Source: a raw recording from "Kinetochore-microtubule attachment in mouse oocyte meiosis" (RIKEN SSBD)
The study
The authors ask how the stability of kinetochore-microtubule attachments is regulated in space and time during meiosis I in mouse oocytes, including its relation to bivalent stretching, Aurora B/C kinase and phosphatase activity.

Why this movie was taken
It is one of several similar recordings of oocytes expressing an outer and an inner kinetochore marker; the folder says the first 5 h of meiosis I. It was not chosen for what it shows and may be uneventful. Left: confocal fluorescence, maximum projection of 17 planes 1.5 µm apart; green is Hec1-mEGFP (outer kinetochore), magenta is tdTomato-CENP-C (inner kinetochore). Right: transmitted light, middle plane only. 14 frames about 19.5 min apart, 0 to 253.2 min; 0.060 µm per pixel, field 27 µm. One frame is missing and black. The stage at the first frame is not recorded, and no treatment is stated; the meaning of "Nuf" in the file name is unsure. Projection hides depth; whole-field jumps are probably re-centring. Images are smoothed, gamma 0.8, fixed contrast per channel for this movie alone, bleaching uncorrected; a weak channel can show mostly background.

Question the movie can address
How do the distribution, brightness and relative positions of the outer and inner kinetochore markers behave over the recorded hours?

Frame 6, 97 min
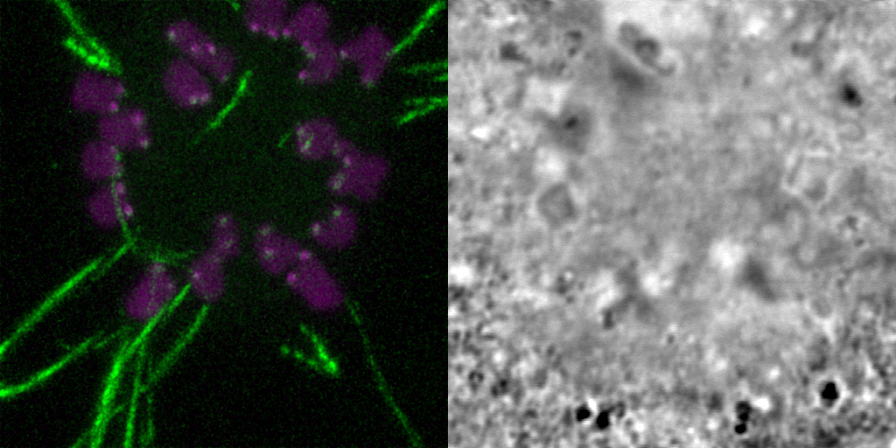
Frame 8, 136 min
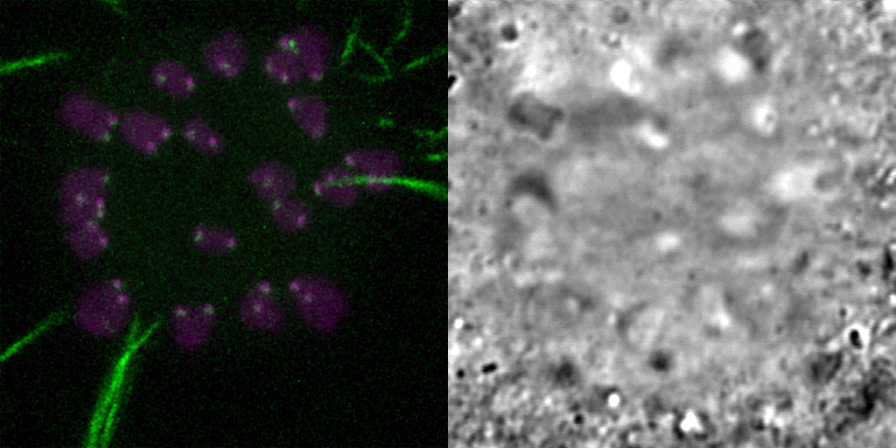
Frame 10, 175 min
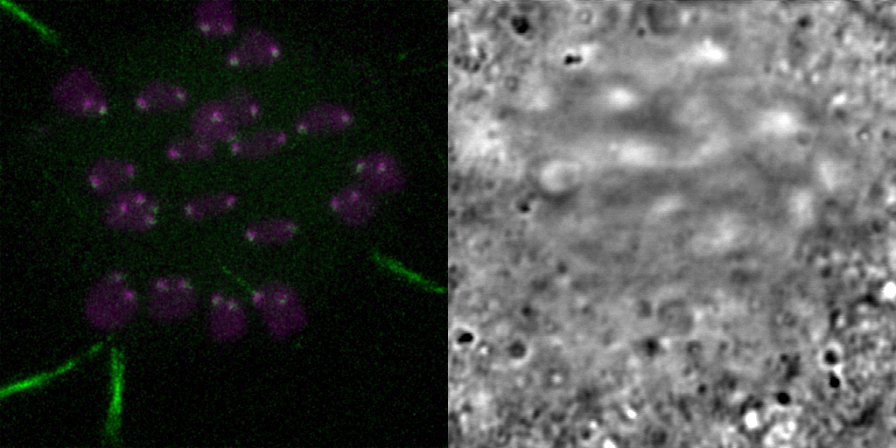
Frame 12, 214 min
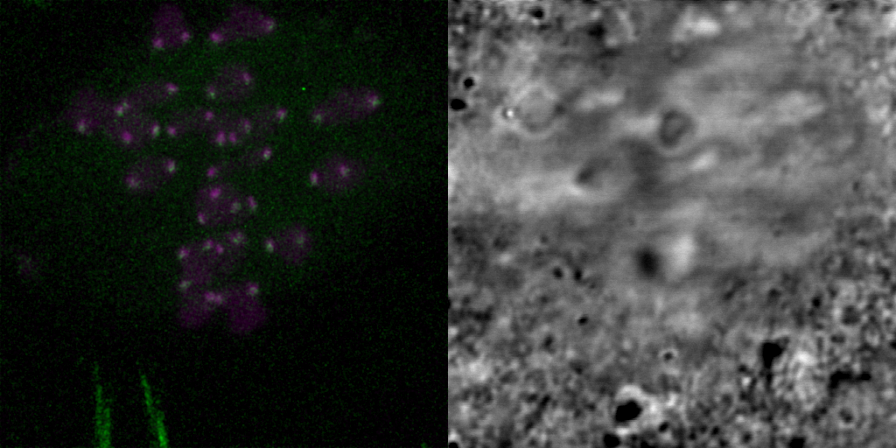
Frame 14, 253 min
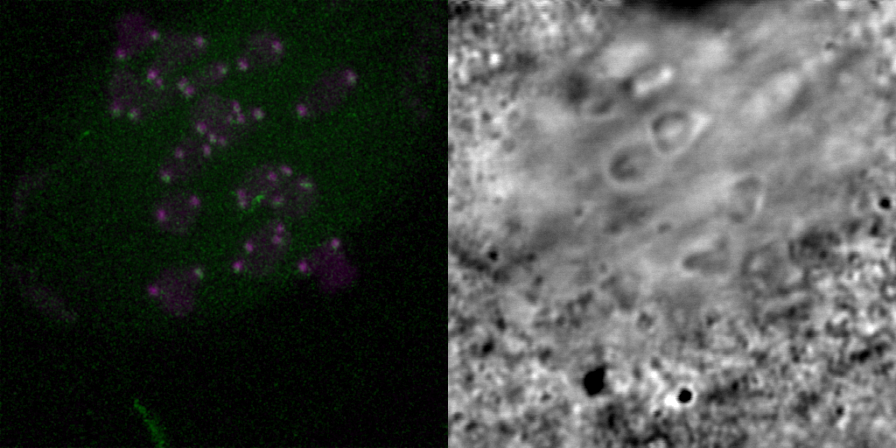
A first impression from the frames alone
Hec1 strongly marks cytoplasmic fibres but never resolves spindle fibres. Seen: cytoplasmic fibres are sharp and bright, and at 97 min one isolated fibre about 5 µm long lies in projection inside the ring and is just as sharp. The spindle region shows only smooth Hec1 haze, even at 214-253 min when transmitted light shows parallel streaks and bivalents share an axis. Inference: if excess Hec1 simply coated microtubules, the dense spindle should look fibrous and brightest. The fibres may therefore be a separate class, such as bundles stabilised by Hec1 or self-assembled Ndc80-complex polymers; 'Nuf' in the file name could mean co-expressed Nuf2, but this is a guess. Alternatively, Aurora kinase activity near the spindle could keep Hec1 off microtubules there (Aurora phosphorylation of the Hec1 tail is known to weaken binding), or dense microtubules may blur in a maximum projection. This matters because a large sequestered Hec1 pool could affect the very attachments being studied.

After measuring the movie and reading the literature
Hec1 lights cytoplasmic fibres, but spindle looks smooth
In four of four mouse egg cells filmed in the first meiotic division, a glowing kinetochore protein marked bright cytoplasmic fibres while the spindle region showed only a smooth glow in projected images; what the fibres are made of, and why the spindle differs, was not tested.

No tubulin channel, single planes or drug treatment exists for these movies, so the cause cannot be decided. What follows separates what is seen from what is guessed.

Hec1 normally works at kinetochores, where chromosomes grip microtubules. In four of four MI oocytes the tagged protein also marks sharp cytoplasmic fibres, while the spindle region shows a haze without a resolved fibre array. In the main movie fibres peak at about 77-104 display units above background at 78-195 min and the haze is about 12-19. The 97 min fibre inside the ring is 5.2 µm long and 0.33 µm wide, as sharp as fibres outside. In 12 MI frames no axial texture was found (oocyte means -0.71 to 0.40), where artificial 20% texture was always detected and 10% was borderline.

Some measurements go the other way. One of two MII spindles, the brightest, hints at weak axial texture: mean z 1.33, 10 of 12 frames positive, and a looser test agreed with its axis. A few faint threads lie inside the main movie's ring, so 'never' is too strong. Maximum projection of noisy planes could itself flatten a dense array of thin fibres; it could not create the fibres, nor blur lone bright ones.

In two of four MI movies dense fibres surround a dark, apparently intact nucleus at the start, so in those cells they precede a visible spindle. Detected fibre signal first rises, probably because crowded fibres merge in the detector, then falls in four of four. Bleaching and fibres leaving the field may contribute. A rod remains through 30 minutes in one of two MII oocytes.

My best guess (about 50%) is that excess Hec1, probably with Nuf2, coats cytoplasmic microtubules and binds spindle microtubules more weakly in M phase. The same laboratory co-injected Ndc80-sfGFP with Nuf2, and Hec1-tail phosphorylation lowers affinity. Against a simple transfer, haze did not rise steadily as fibres declined. Polymers of kinetochore protein (20%) and equally coated but unresolved spindle fibres (18%) remain open. Local Aurora exclusion gets mixed evidence: fibres avoid the haze in some frames and movies and overlie it in others, with coarse masks.

The nearest paper opened describes outer-kinetochore linear elements in worm oocytes. What is left as new is a description in mouse oocytes, probably a reporter-excess effect. The source paper could not be read; the record does not mention the fibres.

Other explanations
(a) Self-assembled Hec1/Nuf2 or kinetochore-protein polymers, about 20%. For: bright long-lived rod in MII L25; worm oocytes form outer-kinetochore linear elements that can eventually lengthen without microtubules in arrested cells (PMC13245919). Against: before breakdown the fibres form a curved network like cytoplasmic microtubules. Not tested.
(b) Same Hec1-to-tubulin ratio everywhere, with spindle fibres hidden by density and the maximum projection, about 18%. For: 10% texture is borderline and 5% invisible; MII L1 hint of axial texture; pixel CV 0.37-0.51 in MI. Against: an equally coated dense spindle should not be several times dimmer than fibres, though thick bundles could explain that.
(c) Haze is mainly soluble protein in the organelle-poor spindle region; compatible with the best guess and (a). For: smooth; against: extra green at MII L1 poles (by eye). Not tested.
(d) Local Aurora activity near the spindle alone keeps Hec1 off, about 8%. For: no fibre pixels over the haze in main frames 10-12, and low in/out density in L7 frames 11-14 (0.05-0.28) and L11 (0.47-0.69). Against: in/out above 1 in main frames 8-9 and L25 frames 9-15. The masks are coarse, may include kinetochore clusters, and projection hides depth, so this test is weak both ways.
(e) Display, bleed-through or saturation alone, under 5%: 4 of 4 MI oocytes, little saturation, no matching magenta fibres by eye.

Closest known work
Nearest: PMC13245919 (opened, passages): outer kinetochore proteins form cytoplasmic linear elements in C. elegans oocytes, reported in oocytes of multiple species; growth needs Nuf2/HIM-10. Same: elongated extra-chromosomal kinetochore-protein structures in oocytes. Differs: not an excess reporter, cortical, other species. Left as new: Hec1-mEGFP fibres in mouse oocytes with a smooth spindle haze, descriptive only.
PMC7253481 (opened, passages): same laboratory, Ndc80-sfGFP with Nuf2 and tdTomato-CENP-C in mouse oocytes; no cytoplasmic fibres in passages read.
PMC3659288 (opened, passages): in GV mouse oocytes most Hec1 is outside the nucleus, on kinetochores only after GVBD; no fibres in passages read.
PMC7054225 (opened, passages): tail phosphorylation lowers NDC80 affinity; NDC80 clusters on microtubules in vitro.
PMC12214816 (opened, passages): NDC80-NUF2 in mouse oocytes; no fibre result in passages read.
PMC6224608 (abstract only): RZZ self-assembles into filaments; different complex.

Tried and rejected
First script failed on a missing module. The loose anisotropy test gave up to 1.6 in MII L1 and 1.3 in MII L25; after eroding the region and adding a noise null the signal weakened but did not vanish in L1. Edge gradients are a possible cause, not a demonstrated one. Thresholded lengths in MII L1 mostly caught merged kinetochores and were not used. Rising haze as fibres dissolve: not supported. Exclusion of fibres from the spindle: mixed, with coarse masks. Spindle-to-cytoplasm ratio: abandoned because the black level is clipped. The last search was refused.

